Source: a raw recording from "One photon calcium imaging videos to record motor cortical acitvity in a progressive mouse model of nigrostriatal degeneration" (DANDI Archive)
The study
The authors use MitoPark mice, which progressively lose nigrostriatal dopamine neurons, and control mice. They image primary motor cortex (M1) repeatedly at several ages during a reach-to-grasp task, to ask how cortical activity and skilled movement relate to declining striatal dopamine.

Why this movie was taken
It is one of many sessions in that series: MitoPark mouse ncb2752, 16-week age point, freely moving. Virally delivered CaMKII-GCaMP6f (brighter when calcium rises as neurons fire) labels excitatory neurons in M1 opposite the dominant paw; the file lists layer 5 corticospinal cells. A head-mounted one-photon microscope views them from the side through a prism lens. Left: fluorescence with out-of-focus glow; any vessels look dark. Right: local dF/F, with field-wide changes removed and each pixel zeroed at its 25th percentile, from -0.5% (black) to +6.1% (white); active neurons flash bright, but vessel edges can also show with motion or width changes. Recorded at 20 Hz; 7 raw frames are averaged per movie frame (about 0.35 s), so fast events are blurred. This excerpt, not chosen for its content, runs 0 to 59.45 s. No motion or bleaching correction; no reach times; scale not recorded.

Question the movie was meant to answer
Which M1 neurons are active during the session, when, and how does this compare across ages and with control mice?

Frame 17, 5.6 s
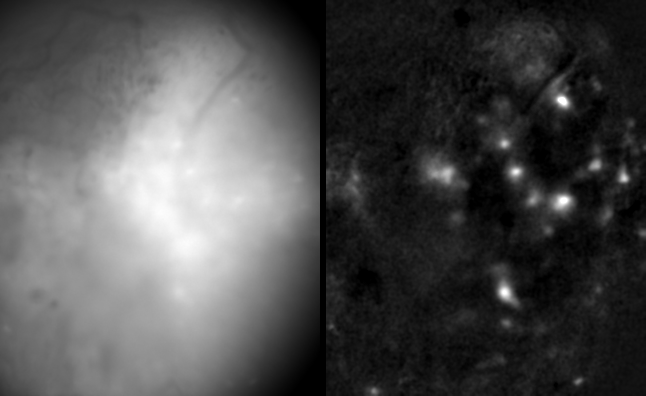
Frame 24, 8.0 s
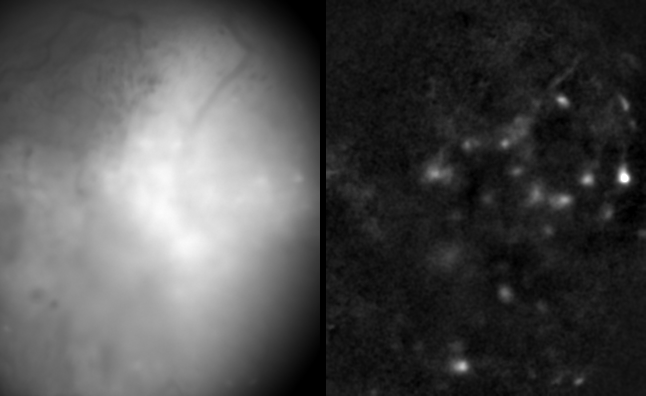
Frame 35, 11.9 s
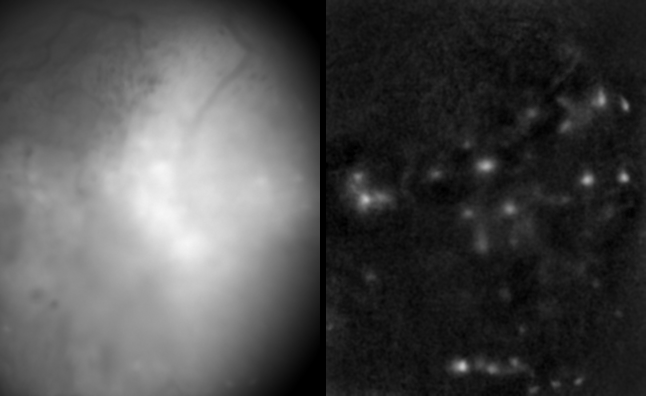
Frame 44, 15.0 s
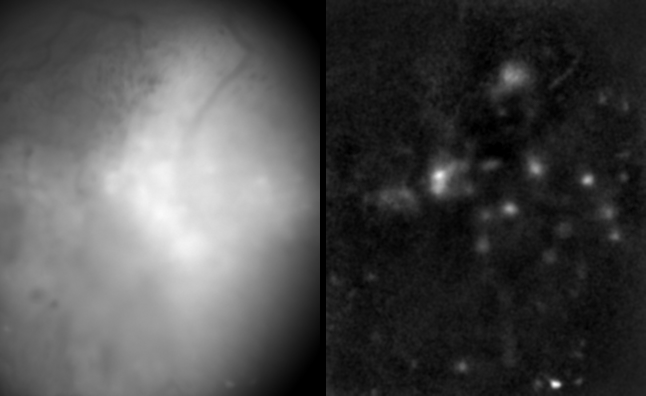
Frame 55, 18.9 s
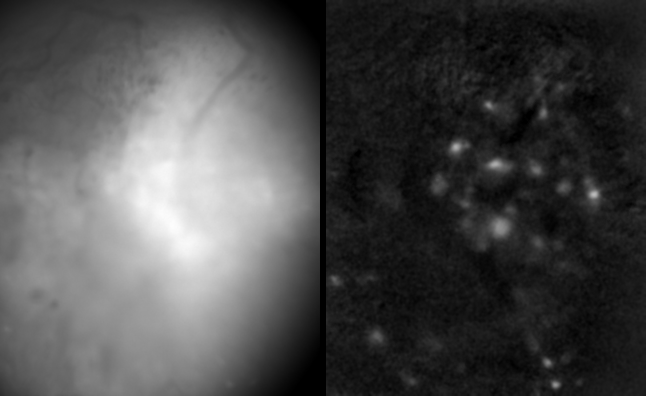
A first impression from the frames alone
A possible apical dendrite segment that lights out of step with its soma. Frames: the teardrop cell is already strong at 6.6 s with no clear slender source above it. By 8.0-8.4 s it carries a thin process pointing at a slender source lying in line with it. At 10.1 s both are bright, and both persist weakly at 11.9 s. At 57.7-59.5 s the slender source returns at the same site and with the same shape, with no comparable signal at the teardrop soma. Known: a prism side view can show apical dendrites lengthwise, and pyramidal dendrites can generate local calcium events. Inference: if the two belong to one neuron, the late event may be a dendritic signal largely uncoupled from the soma. The notes mention both sources but do not connect them. They could also be two separate cells, or a vessel edge.

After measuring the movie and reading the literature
Two nearby sources, probably separate neurons, not one
In one mouse motor cortex movie, a slender spot that lights above a teardrop-shaped cell is most likely not that cell's dendrite: one of its two flashes came about four seconds after the cell's and the other without it, no joining process was found, and it points to one side of the cell.

A pyramidal neuron's apical dendrite can be seen lengthwise through a prism, so a slender source above a teardrop-shaped cell could be its dendrite. The tests that would settle this, full-session 20 Hz traces and morphological tracing, could not be run. What follows concerns one pair of sources in one 59 s excerpt, with two slender events and one clear teardrop event.

Seen: both sources are real. They appear in the fluorescence panel and the processed one and follow neither motion (<=0.2 px) nor the vessel. In the first slender event the teardrop leads by about 3.5-4 s. In the second, at 56-59.5 s, the slender source returns with the same shape while the teardrop stays flat.

The link fails on three tests. Geometry: the slender axis extended misses the teardrop by about 28-31 px, and the teardrop's axis misses the slender source by about 22 px. Continuity: the teardrop has a real stalk close to it, but no teardrop-locked ridge at y 114-134 in either panel. The same test found 3 of 3 visible processes elsewhere and an injected one of 0.48%. Coupling: r 0.51 comes from one overlap, which 8% of circular shifts equal.

Against my reading: that correlation is higher than most pairs reach (3.6% at similar distance), one height in the gap (y 139) is positive, a process dimmer than about 0.5% would be missed, and no parent cell was found for the slender source. The 14-week movie, where the teardrop site was active and the slender site dark, is weak support, because the slender source was not seen there at all.

Three later rises at the teardrop site (23, 26, 37 s) look like soma-only events but have a different footprint, so they are probably another cell (demixing incomplete).

Could processing have produced it? Averaging to 0.35 s cannot create a lag of seconds. The 25 px blur subtraction can darken surroundings, but the left panel gives the same result. One-photon projection collapses depth, so two cells at different depths can look stacked: this may have produced the apparent alignment. The short excerpt limits the event count to two.

Inferred: different neurons, about 85%; uncoupled dendrite of the teardrop cell, about 8%. Whether the slender source is a small soma or another cell's dendrite is untested. The nearest paper opened, PMC6974354, found few distal-only events in layer 5 V1 neurons. The source preprint passages read (PMC13252005) do not discuss dendritic signals. Neighbouring neurons firing separately is ordinary, and nothing new remains.

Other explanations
1. Apical dendrite of the teardrop cell, active without its soma (the first reader's idea): about 8%. For: upward stalk, positive y 139 (in a check its brightest column is x = 304, off the straight line), above-average correlation. Against: seconds of lag, 1 of 2 events with flat soma, no bridge above about 0.5%, axes. GCaMP6f can miss low-rate somatic firing, a small help, since this soma gave 6% earlier.
2. Dendrite of another neuron: about 30%, counted within the 85% above. For: narrow (sigma 1.5 x 3.0 px), tapering. Against: thick end plus thin tail also fits a small soma; the aligned source at (306,122) is silent in the late event (r 0.05).
3. Field-edge optical elongation of a round cell: a possible reason for the shape, not a separate identity. For: in a check its axis lies 2 deg from tangential. Against: over all elongated sources median deviation is 34 deg (chance 45), 28 deg at 14 weeks, with an approximate field centre, so it is neither shown nor excluded.
4. Vessel edge, motion or display artefact: about 3%. Against: seen in left panel, shift <=0.2 px, no vessel correlation.
Remaining about 4%: unspecified.

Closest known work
Nearest: PMC6974354 (Francioni 2019, opened): soma, trunk and tuft calcium of traced single layer 5 V1 neurons in awake mice; strong asymmetric coupling, about 40% of somatic events lost toward the distal tuft, few distal-only events. Same: soma-dendrite question in layer 5. Differs: two-photon, traced cells, V1. Nothing is left as new here: one unlinked pair with two events adds no biological result.
PMC13537764 (eLife 2026, passages only): tuft dendrites and somata of frontal layer 5 ET neurons carry partly different signals; cites independent hemi-trees (Otor 2022, not opened).
PMC13252005 (source, passages): same data, no dendritic analysis seen.
PMC8211867 (macaque motor cortex apical dendrites; abstract only, not opened).

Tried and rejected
Rises at 23, 26 and 37 s as soma-only events: not used, different footprint. NMF to split teardrop from the horizontal source: incomplete. Edge astigmatism as cause of the slender shape: unresolved. Source (306,122) as the parent: aligned, poor timing. Faint curved process at (287-297, 110-155) near 57 s: r with slender 0.50, teardrop 0.28, peak 0.35%, origin unknown; it is evidence that other thin structures lie in the gap. Lag correlation (0.70 at +2.1 s): reflects one shared slow event. Multi-trace pixel regression: near zero in the gap, replaced by the ridge test with controls. 14-week 1-6 s rise as the slender source: broad glow, not the same shape.

